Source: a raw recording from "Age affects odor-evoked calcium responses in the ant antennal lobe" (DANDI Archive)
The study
The authors image the antennal lobe of living clonal raider ants (Ooceraea biroi) during odour delivery, to ask whether odour coding differs between young, nurse-like ants (about two weeks old) and older, forager-like ants (about two months old).

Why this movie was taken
It is one of many recordings covering five general odorants, two alarm pheromones and a solvent control. Here a 20-day-old worker received 48% ethylpyrazine, a general odorant, triggered from 2.4 to 7.4 s. GCaMP6s reports calcium in Orco-positive olfactory sensory axons in the glomeruli. Right antennal lobe, two-photon; up is lateral, right anterior. Top row: mean of 4 planes 25-70 µm deep; bottom row: mean of 4 planes 85-130 µm deep. Left: fluorescence, contrast set per row. Right: dF/F against the first 3 volumes (dark grey none, brighter a rise, black a fall). 40 volumes, 1.21 s apart, 0 to 47.18 s; 0.385 µm pixels. Aligned in x and y only: depth shifts can cause flicker or mottling, and slow dimming can be bleaching. Only 8 of 33 planes are used, so some glomeruli are missed. Not selected for content; may be uneventful.

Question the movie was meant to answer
Does calcium in the glomeruli change around the odour, and if so where, when and for how long?

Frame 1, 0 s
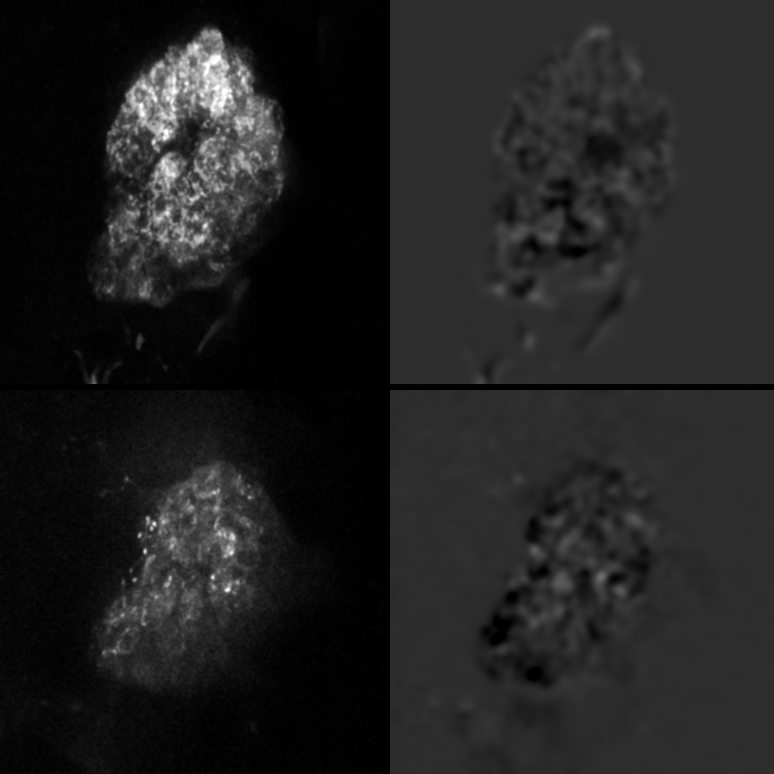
The antennal lobe is the ant's first olfactory relay. Sensory neurons in the antenna send axons here, and those with the same odorant receptor, working with the co-receptor Orco, are thought to converge on a shared glomerulus, where they synapse onto projection neurons and local interneurons. Odour opens the receptor channels, spikes travel to the axon terminals, and calcium enters to drive transmitter release. GCaMP6s reports that calcium only in the Orco-positive axons, so this is the lobe's input, not its output. Ethylpyrazine, due from 2.4 s, tests which glomeruli are driven and for how long.

At 0 s the lobe is at rest, before odour. In the shallow planes, tightly packed glomeruli are filled with mesh-like axon terminals around a dark core with little labelled axon, probably a tract or non-Orco neuropil, and a few labelled fibres lie medial to the lobe. The deeper lobe is dimmer, with bright puncta along its posterior edge, possibly axon bundles or varicosities; depth scattering contributes to the dimness. Resting brightness mixes reporter level with calcium, so brighter glomeruli are not necessarily more active. No whole glomerulus clearly stands out in dF/F. The fine rises and dark patches, strongest medially in the shallow planes and along the deep posteromedial edge, probably reflect depth movement within the baseline itself rather than inhibition.

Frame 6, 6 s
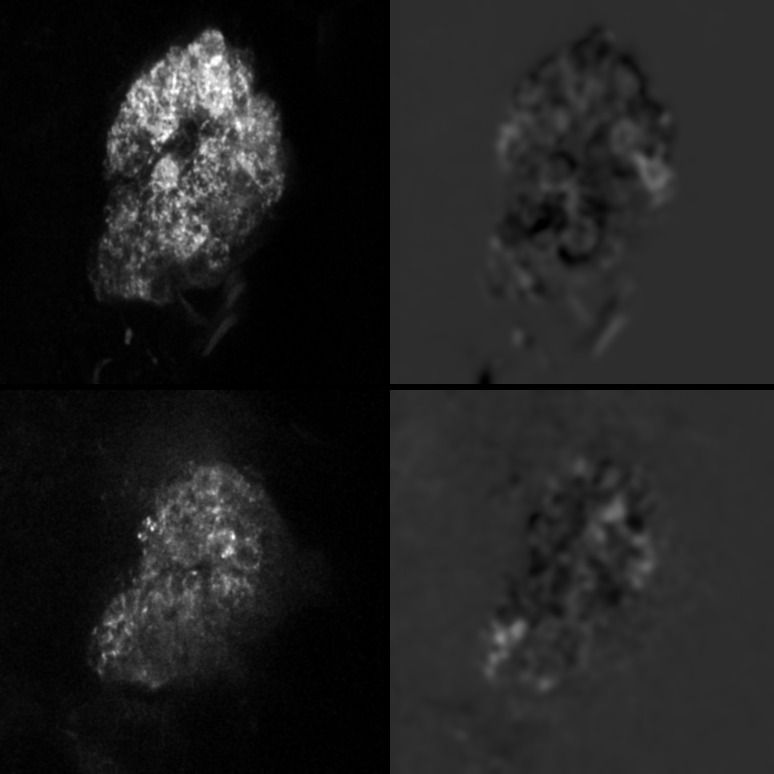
Odour-driven input has probably begun to reach a small part of the lobe. In the shallow planes, axon terminals in one glomerulus-sized patch at the anterior edge gain calcium. The patch is absent at 3.6 s, appears by 4.8 s and is stronger at 6 s, while most of the lobe shows no matching rise. Onset 1-2.5 s after the trigger would fit odour travel to the antenna plus GCaMP6s rise time. So local a rise is what one would expect if only sensory neurons with a few receptor types are driven by ethylpyrazine.

Deep terminals at the posteromedial edge also brighten from 4.8 s, and an anterior deep patch is stronger at 6 s. These are less certain, because the posteromedial edge was dark at 0 and 3.6 s and could be moving through focus. The dark arcs medially in the shallow planes, and the shifting fibres beside the lobe, also look like depth movement, not inhibition. Whether the anterior rise outlasts the odour will test it.

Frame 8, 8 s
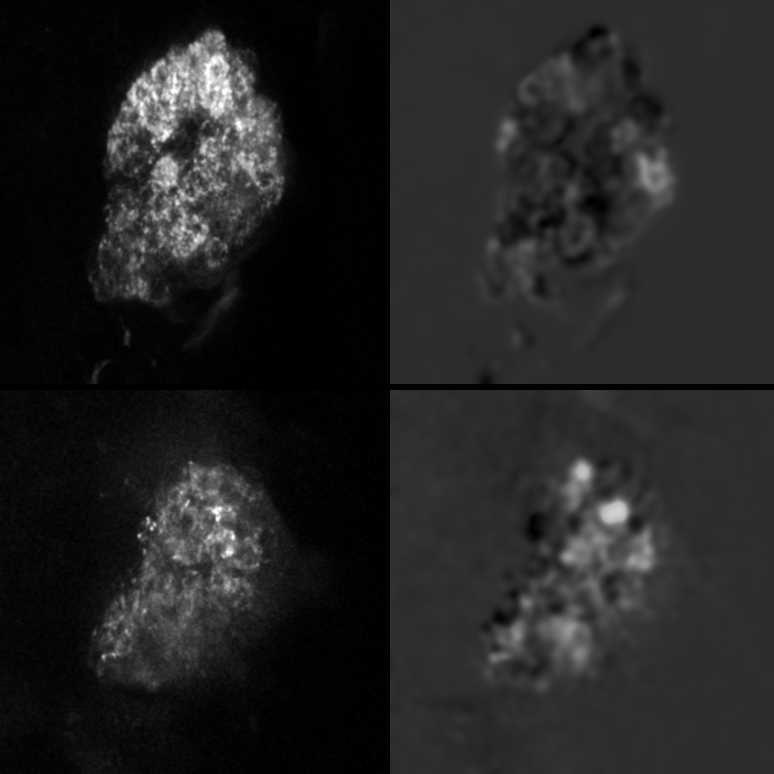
Odour-driven input now looks strongest in the deep lobe. Axon terminals in one compact, glomerulus-sized patch on the anterolateral side, faint at 6 s, load steeply with calcium by 7 s, and the patch is larger at 8 s. A second small patch at the lateral tip follows, becoming strong only at 8 s. In the fluorescence, bright terminals appear at the first site. The shallow anterior terminals hold their rise, so that response has lasted several volumes.

The valve closed at about 7.4 s, yet the deep signal is still growing. Odour lingering at the antenna and slow GCaMP6s kinetics could both explain this, as could continued firing.

Weaker rises deep in the lobe's middle and medial parts are less secure: the deep glomerular outlines have also changed, which suggests a depth shift that could contribute even at the strongest sites. The posteromedial edge now mixes rises with adjacent falls, favouring movement over odour response there.

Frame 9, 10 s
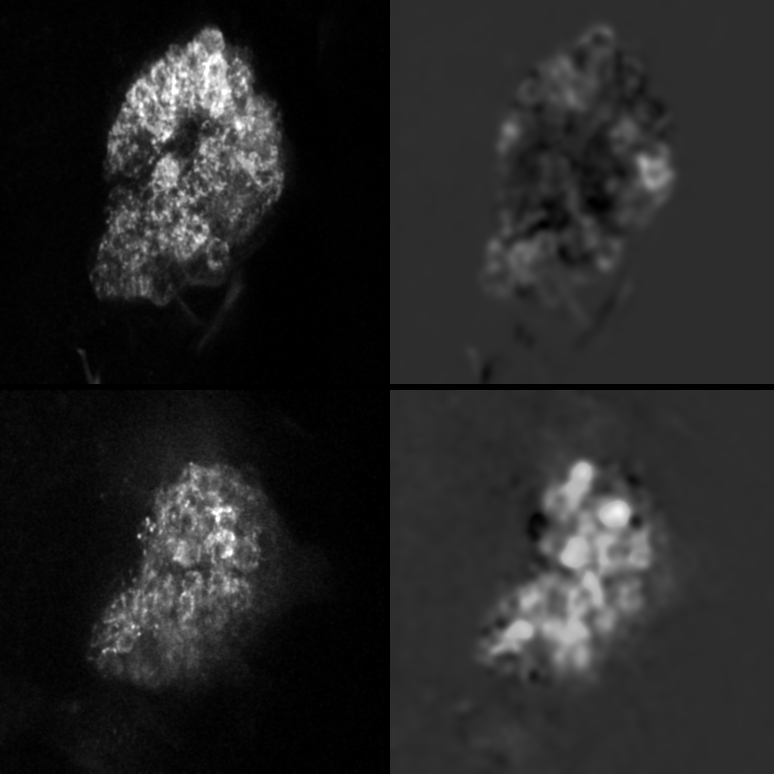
Calcium in the deep axon terminals is still climbing 2-3 s after the valve closed, and the rise is spreading from its first sites to most of the deep lobe. The anterolateral patch remains the strongest, roughly tripling its resting fluorescence. The lateral-tip response spreads posteromedially, perhaps into a neighbouring glomerulus. A third compact patch, in the middle of the lateral half, goes from a weak, ragged rise to a solid one, about +110%, and terminals there brighten in the fluorescence too. These additions could be more weakly driven receptor types, or slower GCaMP6s build-up, while odour lingers.

Within one volume the mean deep signal goes from about +20 to +46%, including the medial half. New glomerular outlines appear there and the fibres beside the lobe shift, so some depth movement contributes, but so large a gain across the whole deep lobe is probably mostly calcium. The shallow anterior terminals rise a little further, and a patch at the posteromedial end of the shallow lobe now brightens too. Most of the shallow lobe does not, which argues against input to every glomerulus.

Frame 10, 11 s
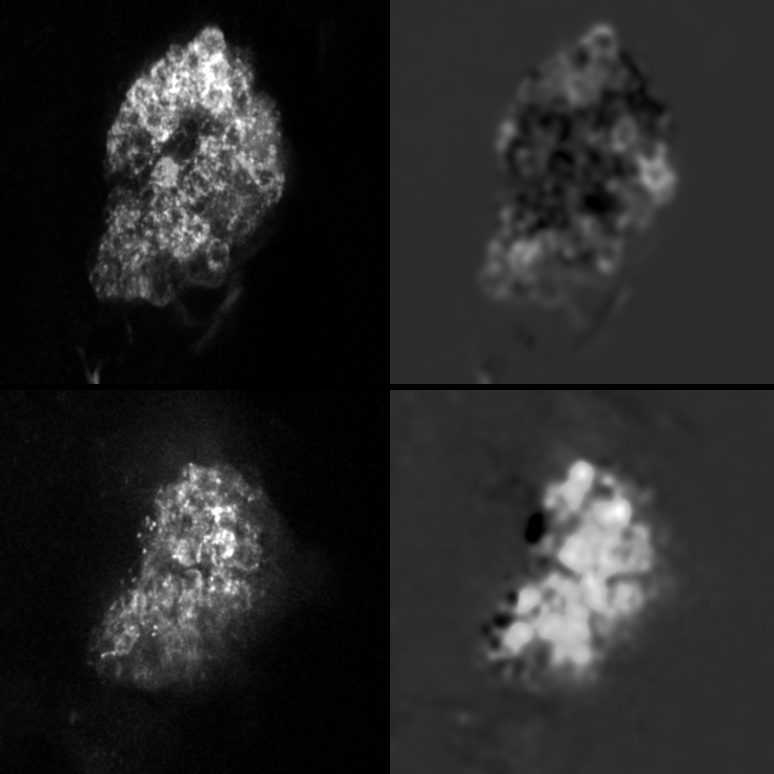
Most of the deep lobe's axon terminals now appear to be gaining calcium, almost 4 s after the valve closed. The mean deep signal reaches about +68%, and the rise fills both halves. A dark cleft between the halves and new glomerular outlines sharpen in the fluorescence, so the tissue has also shifted somewhat in depth. Displacement alone is an unlikely cause: judging from how brightness falls between the two depth ranges, it would take a shift of roughly 25 µm, well over one plane spacing, while the deep glomerular pattern stays largely recognisable between volumes. Lingering odour with continued firing would fit better, though a response to something other than the odour cannot be excluded in a single trial.

The anterolateral deep terminals stay the strongest but grow little, so their calcium may be nearing a plateau. The middle-lateral patch keeps growing as it merges into the broad rise. Small falls along the posterior edge and in the shallow lobe's centre are better explained by movement than by inhibition.

The shallow anterior terminals keep their rise but look more ring-like, perhaps a glomerulus cut at a different depth. The shallow posteromedial rise strengthens together with the deep one.

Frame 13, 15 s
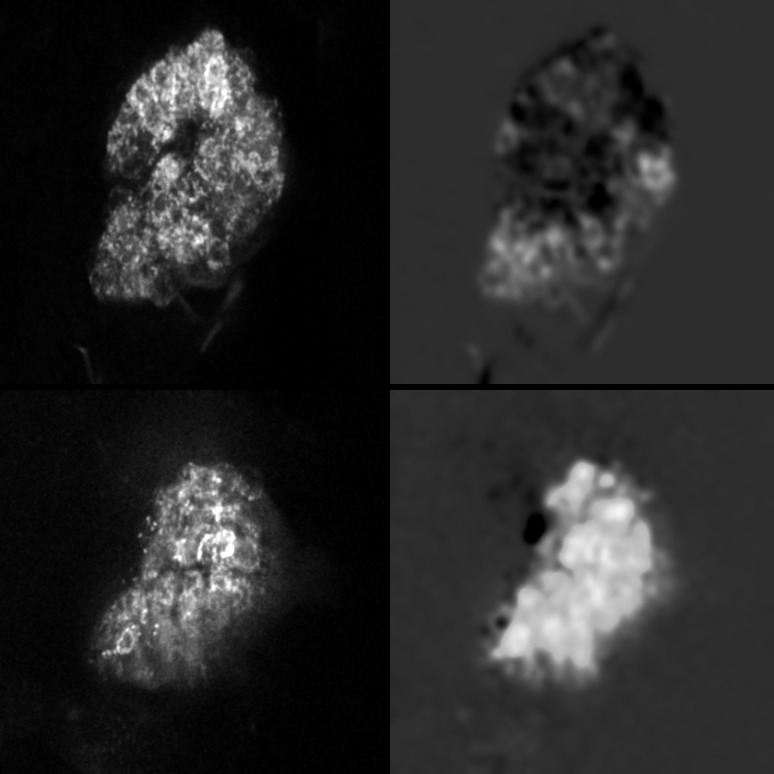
The deep lobe keeps loading with calcium overall, while its strongest odour-driven terminals stop gaining. About 7 s after the valve closed, the anterolateral patch holds at roughly three times its resting fluorescence, a plateau. Elsewhere the rise fuses across both halves and erases most gaps between glomeruli; the mean deep signal goes from about +68 to +94%, with the medial half catching up last. Lingering odour, continued firing or slow calcium clearance could sustain it.

Tissue is also moving back and forth: the dark posterior spot breaks up by 12-13 s and re-forms at 15 s, while ring-like glomerular outlines come and go posteromedially. The broad rise does not reverse with that spot, so this rocking is not what makes the deep lobe bright. A slower depth drift could add to it.

In the shallow lobe, the posteromedial end rises further, to about +90%, in step with the deep terminals, so it probably shares their calcium rise. Falls deepen at the anterolateral edge, where tilt or drift explains them better than inhibition. The anterior shallow terminals keep their rise throughout, steady evidence of local, prolonged input.

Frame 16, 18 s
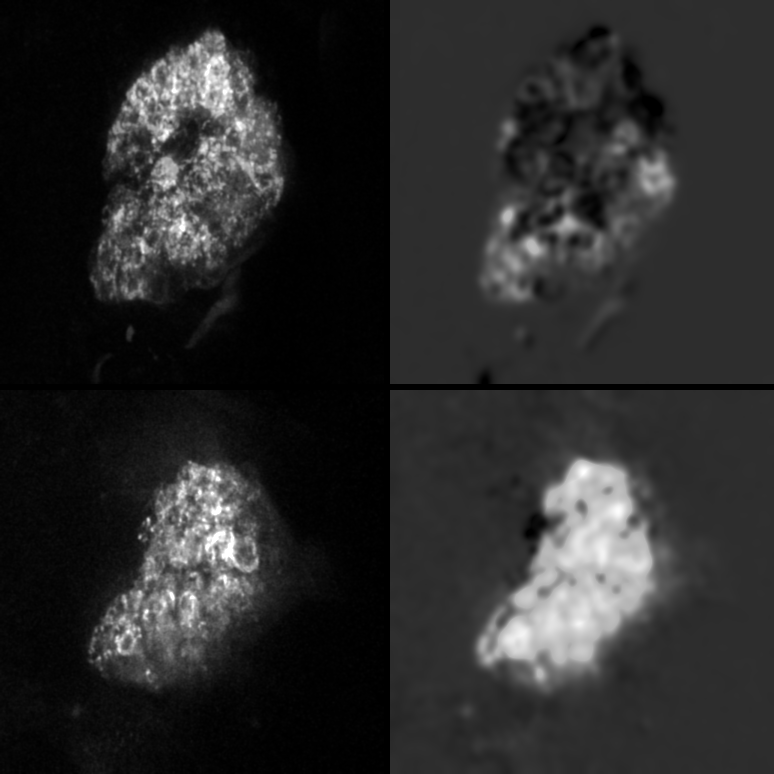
Calcium across the deep lobe is near its fullest, about 9-11 s after the valve closed. The mean deep signal holds at roughly twice its resting value from 16 to 18 s, and nearly all of the deep lobe takes part. The tissue meanwhile jumps between 17 and 18 s: a ring-shaped glomerulus stands out just anterior to the brightest anterolateral terminals, elongated outlines sharpen medially, and small dark gaps pierce the broad rise. The mean signal hardly changes across that jump, so movement redraws the pattern without making the rise. The anterolateral terminals change shape but keep their roughly threefold fluorescence.

In the shallow lobe, the mottled posteromedial rise, strongest at 17 s, breaks into small bright spots beside new falls as the medial fibres jump. Axon terminals would be unlikely to gain and lose calcium in such a fine mosaic at once, so that change is movement.

The shallow anterior terminals keep their ring-like rise almost 11 s after the valve closed. GCaMP6s releases calcium within seconds at most (PMC5138832), so lasting signal needs lingering odour, continued firing or slow calcium clearance; depth drift could add a little.

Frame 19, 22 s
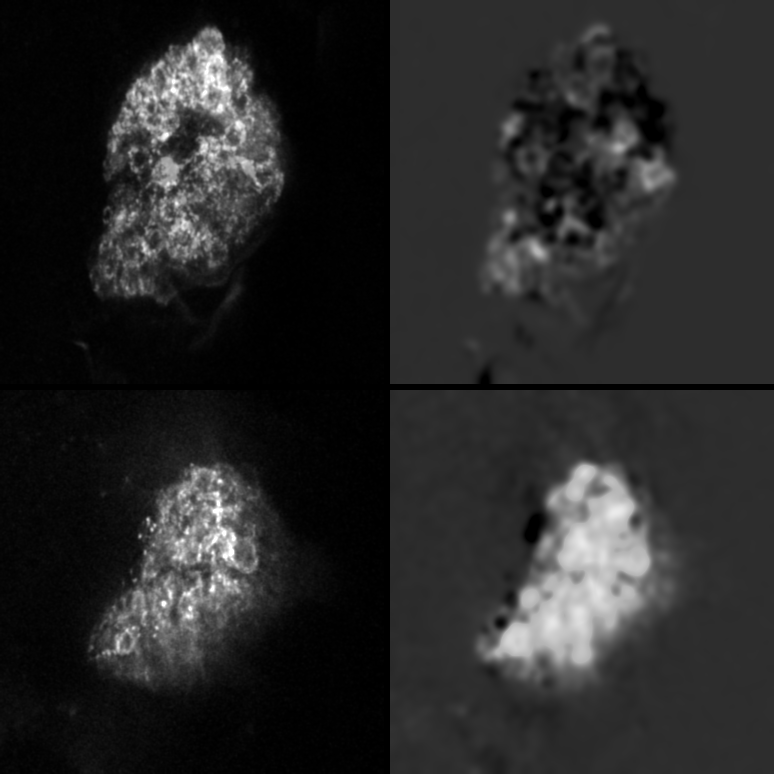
The deep lobe's calcium begins to fall, with no sign of newly recruited odour input. The mean deep signal slips from about +104% at 18 s to +84% at 22 s, and gaps widen between the halves and posteriorly. The loss also shows between 18 and 21 s, when the tissue lies in nearly the same position, so it is probably real clearance as odour or firing subsides.

The lobe is meanwhile rocking, mainly between two positions. At 18 and 21 s the deep posteromedial edge forms a raised arc and the posterior dark spot is broken. At 19 and 22 s the arc is replaced by falls and the spot is compact. Calcium in axon terminals would hardly toggle along a whole edge like this, so muscle contraction or haemolymph pulsation is probably moving the tissue, perhaps faster than the volumes can sample.

The anterolateral deep terminals lose only a little. In the shallow lobe, the anterior terminals' rise looks less ring-like at 22 s, almost 15 s after the valve closed, but is nearly as strong. A neighbouring round patch strengthens and the lateral tip changes from fall to faint rise in the same volume, both probably displacement.

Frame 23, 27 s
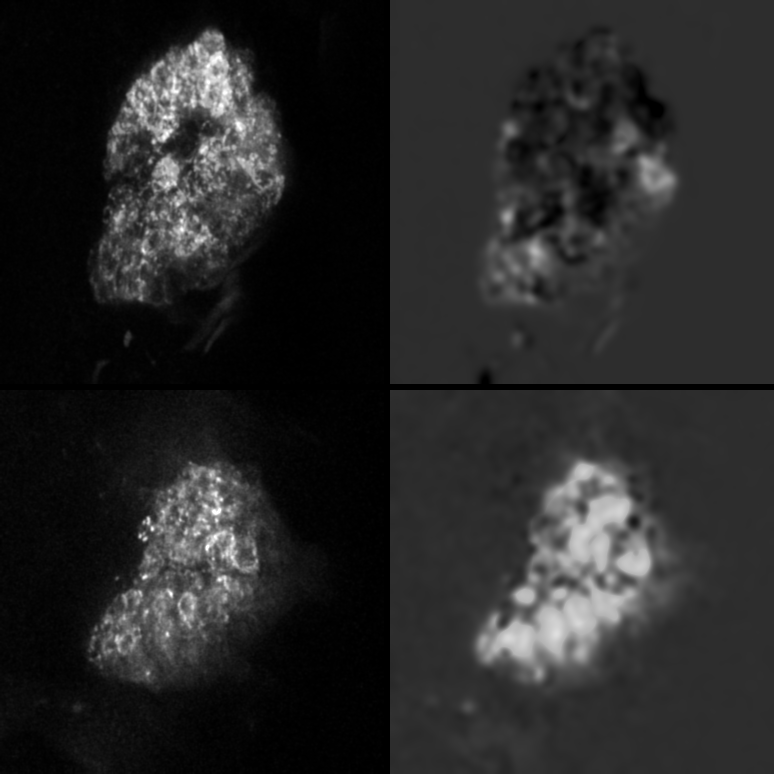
The deep lobe's terminals are losing calcium while the tissue keeps rocking. The mean deep signal falls from about +84 to +63%, and the loss holds between volumes in similar positions. The compact posterior dark spot is present at 22, 23 and 25 s and absent at 24 and 27 s, yet gaps widen from 22 to 25 s along the posterior side of the cleft, and from 24 to 27 s between the halves and around the anterolateral terminals. By 27 s the rise is split into glomerulus-sized islands, and elongated glomerular outlines line the medial half. The islands may be terminals with the slowest clearance, but slow depth drift could also redraw them, so they cannot be counted as odour-selective glomeruli. The anterolateral terminals decline too, though still more than doubled.

In the shallow lobe, the anterior terminals keep a clear rise of about +65% at 27 s, almost 20 s after the valve closed, while the neighbouring round patch weakens. The anterior terminals therefore outlast the decline of the broad deep rise, which fits prolonged firing or slow calcium clearance there; a lasting displacement remains possible.

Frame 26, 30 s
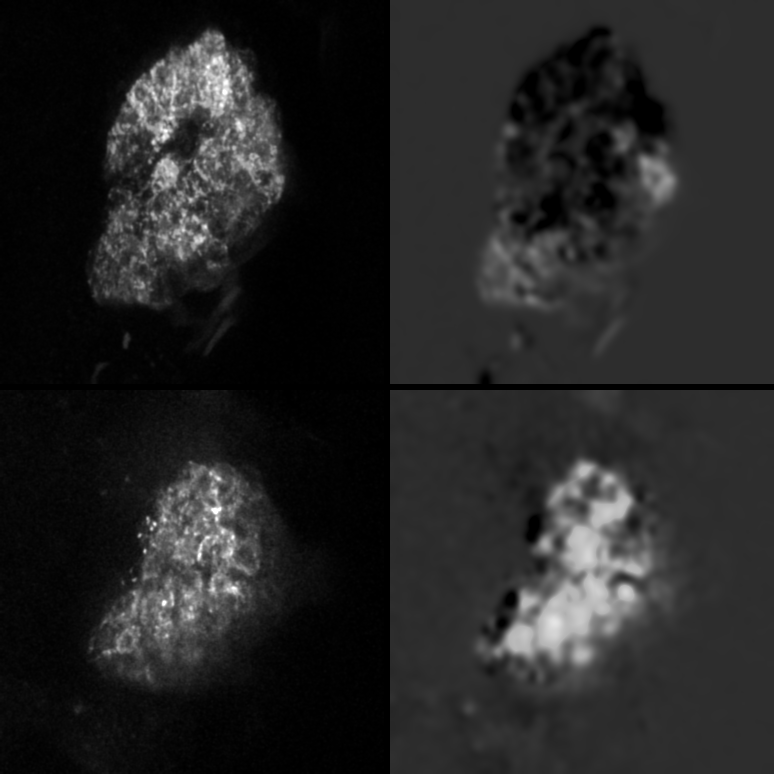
The deep lobe's terminals keep losing calcium, from about +63 to +51% on average. The loss appears between 28 and 30 s even though the deep outlines match well, so clearance probably contributes alongside drift. Dark patches open along the deep posterior edge at 28 s and are larger by 30 s, and the posteromedial rise breaks into mottled falls. The medial fibres lie alike at 27 and 30 s, having shifted in between, so the tissue does not move as one block and these edge changes are mostly movement.

At the anterior edge just lateral to the cleft, a solid glomerulus-sized rise hollows into a crescent by 28 s and thins to a band by 30 s, while its outline in the fluorescence also changes. Calcium clearance alone would not redraw that outline. The rise persists in the centre and middle of the medial half, where a round, glomerulus-sized patch is now among the strongest signals, still almost three times its resting value.

Falls deepen across the shallow lateral half, consistent with drift plus some bleaching; inhibition is not needed. The anterior shallow terminals still hold their ring-like rise about 23 s after the valve closed, against that general dimming, which favours calcium over bleaching or a lobe-wide shift.

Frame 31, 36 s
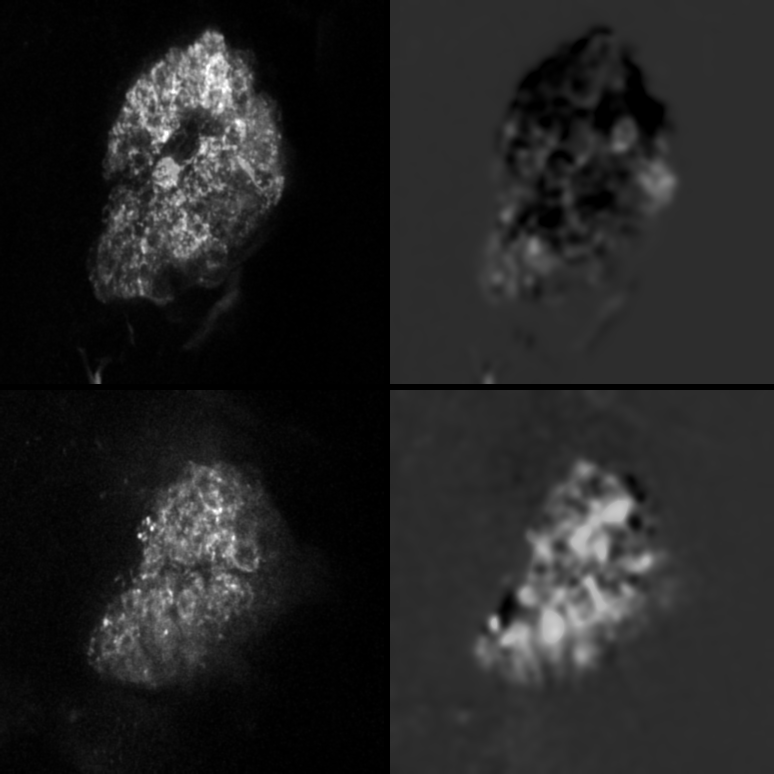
The deep lobe's calcium keeps declining, from about +51 to +37% on average, and its rise visibly breaks up. The medial half still carries a nearly continuous rise at 33 s. By 34 s it has split into islands and a bar narrower than a glomerulus, while the medial edge, mottled with falls at 30 s, becomes a raised arc. Over half of the interval's loss comes in that one step as the tissue swings, so movement exaggerates it. That arc dissolves into streaks by 35 s but the gaps stay open, and the mean signal does not recover, so gradual clearance from the axon terminals probably underlies the break-up. The anterolateral patch survives at about twice its resting value, though now bar-shaped, and the round medial patch also persists.

In the shallow lobe, the posteromedial rise fades with the deep one. More than 25 s after the valve closed, the anterior terminals weaken from about +63 to +39%, their first clear decline, while staying raised. The small round patch just lateral to them keeps a modest rise that stands out more as its surroundings darken, and is not late odour input.

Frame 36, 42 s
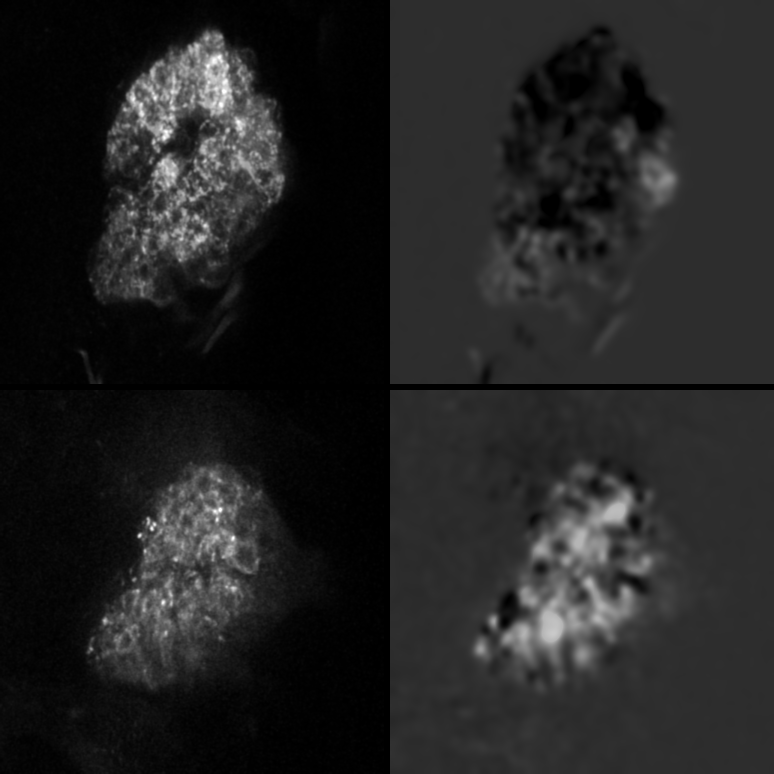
The lobe shows no clear new odour input. Its deep axon terminals end the interval with a weaker, more broken rise, about +28% on average, but movement still sets much of the pattern. At 40 s the medial half partly refuses into a broad rise and falls open between the halves anteriorly. At 41 s its medial edge forms a raised arc, and by 42 s that arc is fragmented. Because gaps close again, rocking explains these swings, on top of a slow loss of calcium.

Through them, the anterolateral bar stays near twice its resting value and the round, glomerulus-sized patch in the medial half a little above that, while the lateral tip has nearly faded. Clearance therefore seems to differ between glomeruli. About 35 s after the valve closed, such persistence could come from continued firing or slow calcium clearance; a lasting depth offset could contribute, especially at the medial patch.

In the shallow lobe, the small round patch beside the anterior terminals weakens in outline by 42 s as the dark core changes shape and the medial fibres shift, so movement probably alters how it is cut. The posteromedial rise also weakens, while the anterior terminals remain raised, near +45%, and again look ring-like, without clear recovery to baseline.

